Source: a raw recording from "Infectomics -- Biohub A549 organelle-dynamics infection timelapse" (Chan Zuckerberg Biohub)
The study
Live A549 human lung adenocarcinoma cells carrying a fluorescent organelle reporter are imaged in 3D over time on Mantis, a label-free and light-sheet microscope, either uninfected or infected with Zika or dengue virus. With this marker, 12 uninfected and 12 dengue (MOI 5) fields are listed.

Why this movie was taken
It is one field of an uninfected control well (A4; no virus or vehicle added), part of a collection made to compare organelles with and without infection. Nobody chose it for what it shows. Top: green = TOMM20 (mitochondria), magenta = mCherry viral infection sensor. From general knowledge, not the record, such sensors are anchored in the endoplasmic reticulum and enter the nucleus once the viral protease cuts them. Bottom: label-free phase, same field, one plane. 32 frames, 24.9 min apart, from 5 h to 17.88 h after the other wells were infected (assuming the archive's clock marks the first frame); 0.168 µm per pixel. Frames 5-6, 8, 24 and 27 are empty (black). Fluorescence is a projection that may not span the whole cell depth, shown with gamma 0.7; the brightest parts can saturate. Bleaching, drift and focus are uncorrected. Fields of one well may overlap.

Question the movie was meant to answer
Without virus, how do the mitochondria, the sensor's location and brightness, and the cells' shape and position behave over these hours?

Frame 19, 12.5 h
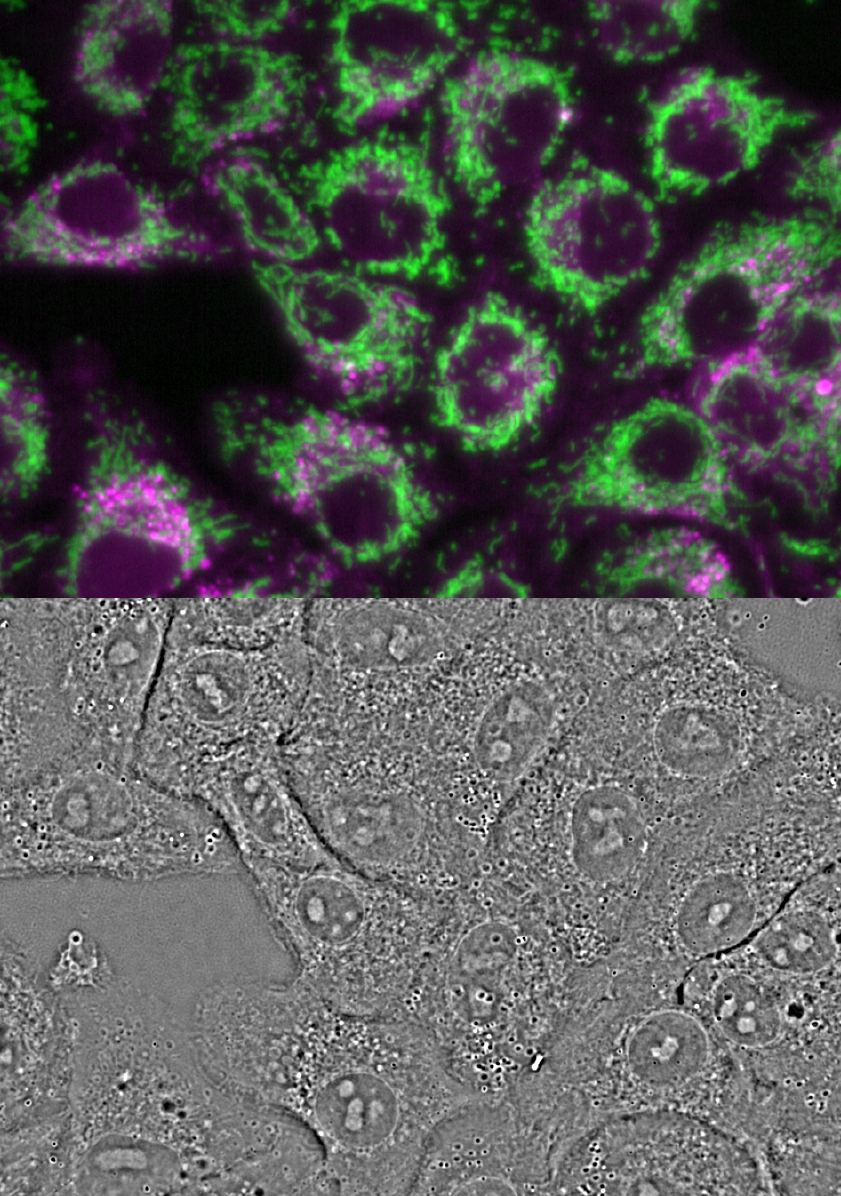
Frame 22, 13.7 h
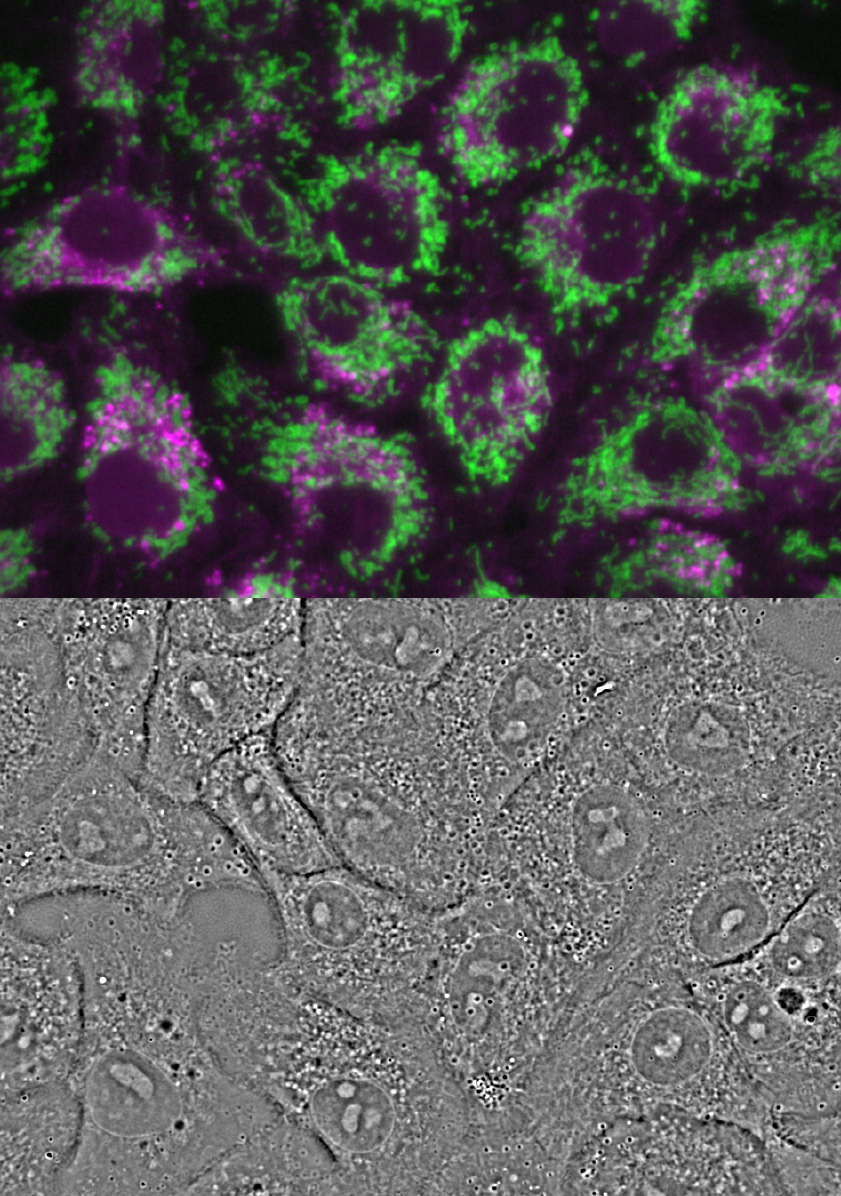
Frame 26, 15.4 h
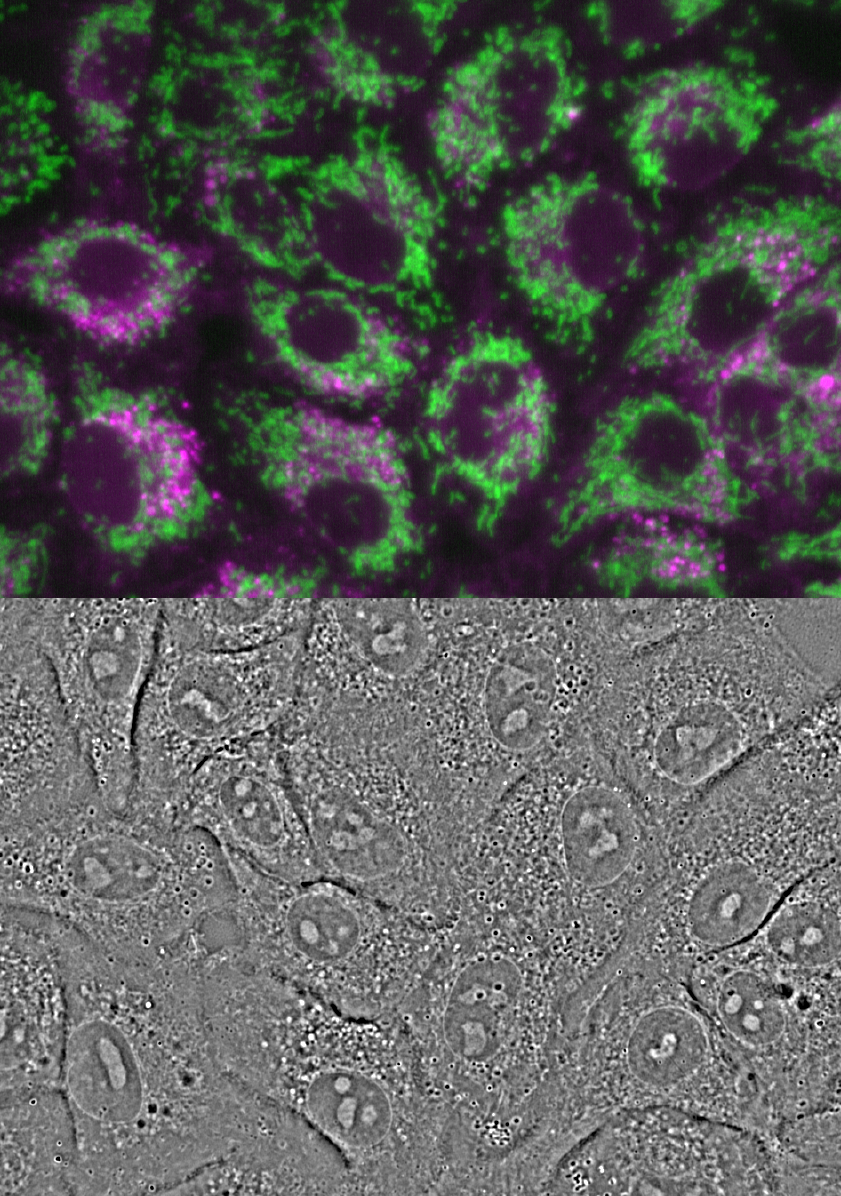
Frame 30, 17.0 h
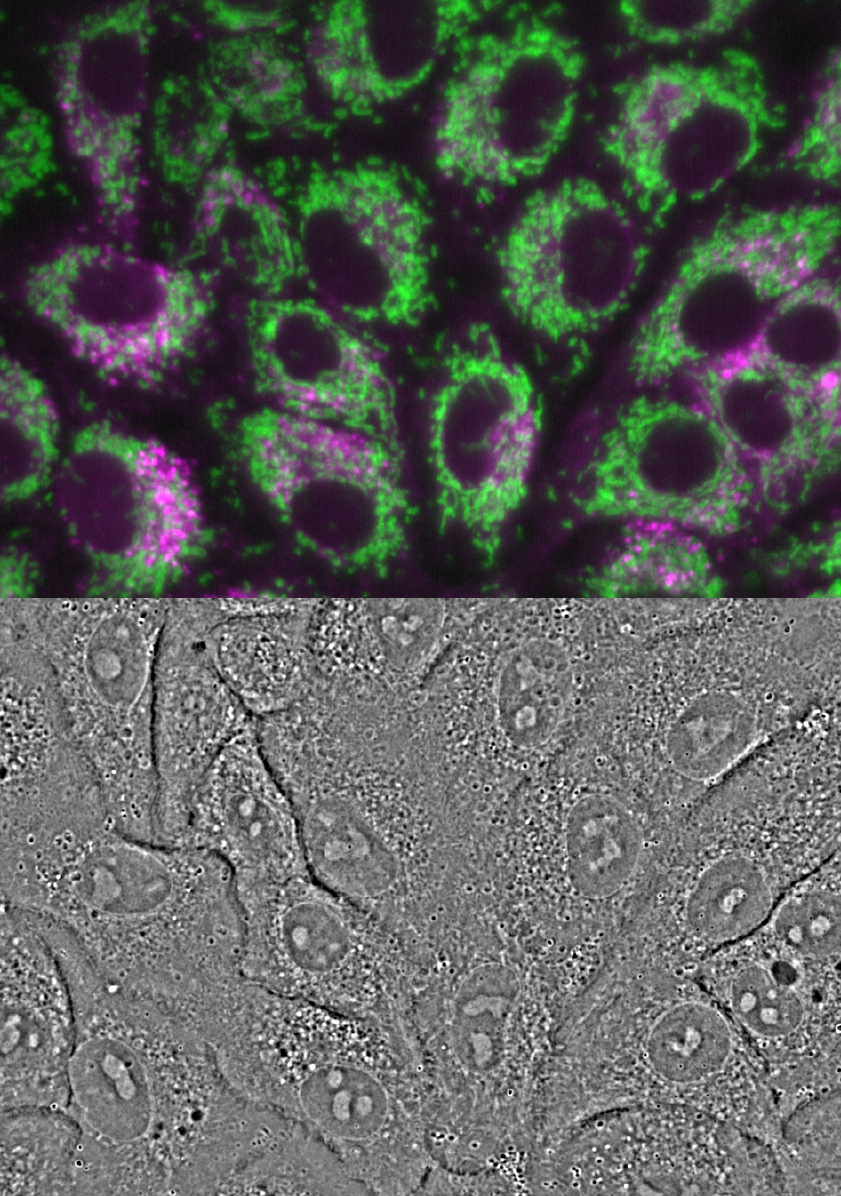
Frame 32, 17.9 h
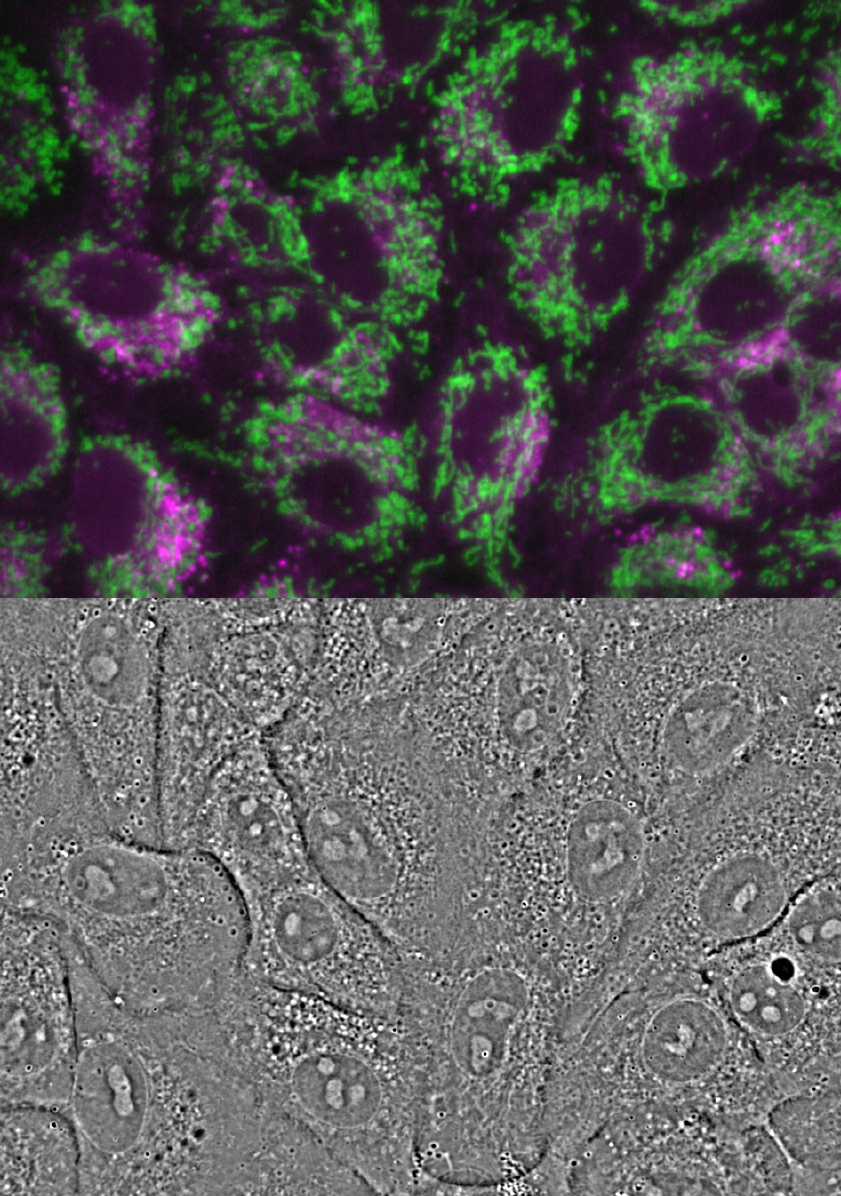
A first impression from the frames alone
Sensor-rich organelle caps come to face the closing gap and keep facing it after closure. By about 15.0-15.4 h the sensor puncta of four neighbouring cells lie on the sides of their nuclei that roughly face the last pocket. The upper-shore daughter has its cap below the nucleus, and the migrating cell has it on the pocket side. The lower-flank cell's cap has turned from the bay-facing side to above the nucleus. The inner-shore cell's cap sits below and was there from the start. The arrangement is still largely present at 17.9 h, after the gap has become a border. My earlier note read the migrating cell's shift as lost polarity after contact. Re-aiming toward the one remaining pocket fits at least as well. In wounded monolayers Golgi and centrosome often reorient toward the edge. Persistence for over an hour after closure would suggest polarity memory. Puncta identity is unknown, and four cells could align by chance.

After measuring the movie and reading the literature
Organelle caps do not jointly face the gap
Four cells around a closing gap were thought to turn the same organelle cluster toward it and hold it there, but at the last stage of closure only two of the four pointed within 45 degrees of it, only one did so after it shut, and three of ten other cells did as well.

What cannot be tested comes first: no other opened movie closes a gap, no Golgi or centrosome marker exists, and only four border cells were named. The test that could be run, angle to the gap against other cells, came out against the claim.

The claim is that four uninfected A549 cells bring sensor-rich organelle caps round to face a closing gap and keep them there. The gap is real: about 24,700 px at 12.5 h, 429 px at 15.4 h, none by 16.2 h. The caps are real too, and roughly where the reader put them in image terms. Measured against the pocket, they share no aim. At 15.0-15.4 h two of four lie within 45 degrees, against three of ten other cells; after closure one of four, against three of ten. The inner-shore cap is off by about 110 degrees throughout. The upper daughter is 36-61 degrees off from 12.5 h on. The lower-flank cap was aimed at the pocket at 12.5 h, and its turn moved it 20-30 degrees off. Only the migrating cell is well aimed, within 2 degrees at 13.3 and 14.1 h; it then passes -29, -51 and -80 degrees by 17.9 h.

Group alignment goes down, not up: mean cosine 0.56 at 11.2-12.5 h, 0.49, then 0.44. The early value is near significance (p=0.055-0.07; 0.048 with a fifth shore cell counted), so a weak, ordinary edge bias before closure is not excluded. The best common target is the border between two cells whose caps lie face to face.

Why did the migrating cap turn? In that cell the nucleolus turned 77 degrees with it, seen separately in phase. I therefore tested nuclear-texture rotation in 13 cells: cap and nuclear turns agreed (r=0.82, p=0.0003). The same test in eight cells of a second field failed (r=0.31, p=0.22), and three caps there moved without a matching nuclear turn. A nuclear lead of about 100 min appeared in the migrating cell only. Turning of the interior is thus a fair description of that cell, not a rule; its cause is unknown.

Could the data handling have produced this? The projection may omit depth, nuclei were hand-placed and cells were divided by nearest nucleus, so single angles carry about 2-11 degrees of error, too little to rescue the claim.

Organelles ahead of the nucleus in advancing cells, following motion with delay, are known for the Golgi (PMC8963884; PMC7912252). The record has no paper. Nothing new is established.

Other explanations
1) Collective re-aiming toward the last pocket (about 5%). For: migrating cell within 2 deg at f21-23; positive cosine 0.49. Against: only 2/4 within 45 deg at f25-26, inner-shore cell at 113 deg, cosine falls 0.56 to 0.49 to 0.44.
2) Polarity memory after closure (about 3%). For: upper daughter and lower-flank caps stay put. Against: 1/4 within 45 deg after closure; migrating cell ends at -80 deg; caps of other cells are as stable (C3 range 15 deg, C7 23 deg).
3) Ordinary weak edge bias of advancing cells before closure (about 40%; compatible with the main explanation). For: early cosine 0.56 vs 0.02. Against: p=0.07; upper daughter and inner-shore cells off by about 57 and 103 deg.
4) Loss of front polarity in the migrating cell after contact (about 35% for that cell; compatible). For: the cap turns after its front meets the upper shore, about f21-22 by eye. Against: the nucleolus is already turning at f20-21 (-10, -23 deg).
5) Projection, focus or sampling artefact of the appearance of facing (about 5%). The projection may omit depth and could bias a cap angle; angles survive jitter and M's turn is seen in single-plane phase.
6) Puncta identity (Golgi, lysosome or other) is untested.

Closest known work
Nearest opened: PMC8963884 (passages read). Live RPE1 cells: nucleus-Golgi axis aligns with migration direction (-10 +/- 33 deg, 17 cells), follows motion with a delay, is not instructive, and reorients over about 3 h toward imposed Cdc42 activity. Same: organelles ahead of the nucleus in a moving cell. Differs: identified Golgi/Rab6, single cells, no gap closing.
PMC7912252 (passages read): Golgi polarization in MDA-MB-231 wound edges, leaders more polarized than centre cells. Differs: stained Golgi, other cell line; the passages read do not cover polarity after closure.
PMC6373915 (passages read): nuclear orientation and Golgi-nucleus position measured separately in fibroblasts on wrinkling substrates. Differs: no closure.
Abstracts only: PMC12058119 and PMC5021942 (Golgi reorientation toward the migration front); PMC4552721 (repolarisation after collision).
Left as new: nothing established. The one-cell turn of cap and nucleus during closure was not found in these sources, but three searches on nuclear rotation or co-rotation were not exhaustive.

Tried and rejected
Automatic nuclear tracker: drifted off nuclei, replaced by hand placement. Smoothed-signal cap measure: same pattern. E8 reclassified as border cell: no change of conclusion. Nucleus-leads-cap as a general rule: M peaks at lag +4 frames (r=0.85) but pooled r is flat at 0.50-0.57 from lag 0 to +5, so rejected. Cap-nucleus co-rotation as a general rule: held in 13 main-movie cells, failed in 8 cells of other3. Needed but impossible here: a second clean closure, Golgi/centrosome markers, membranes, more border cells; the cell at the left edge was not measured.

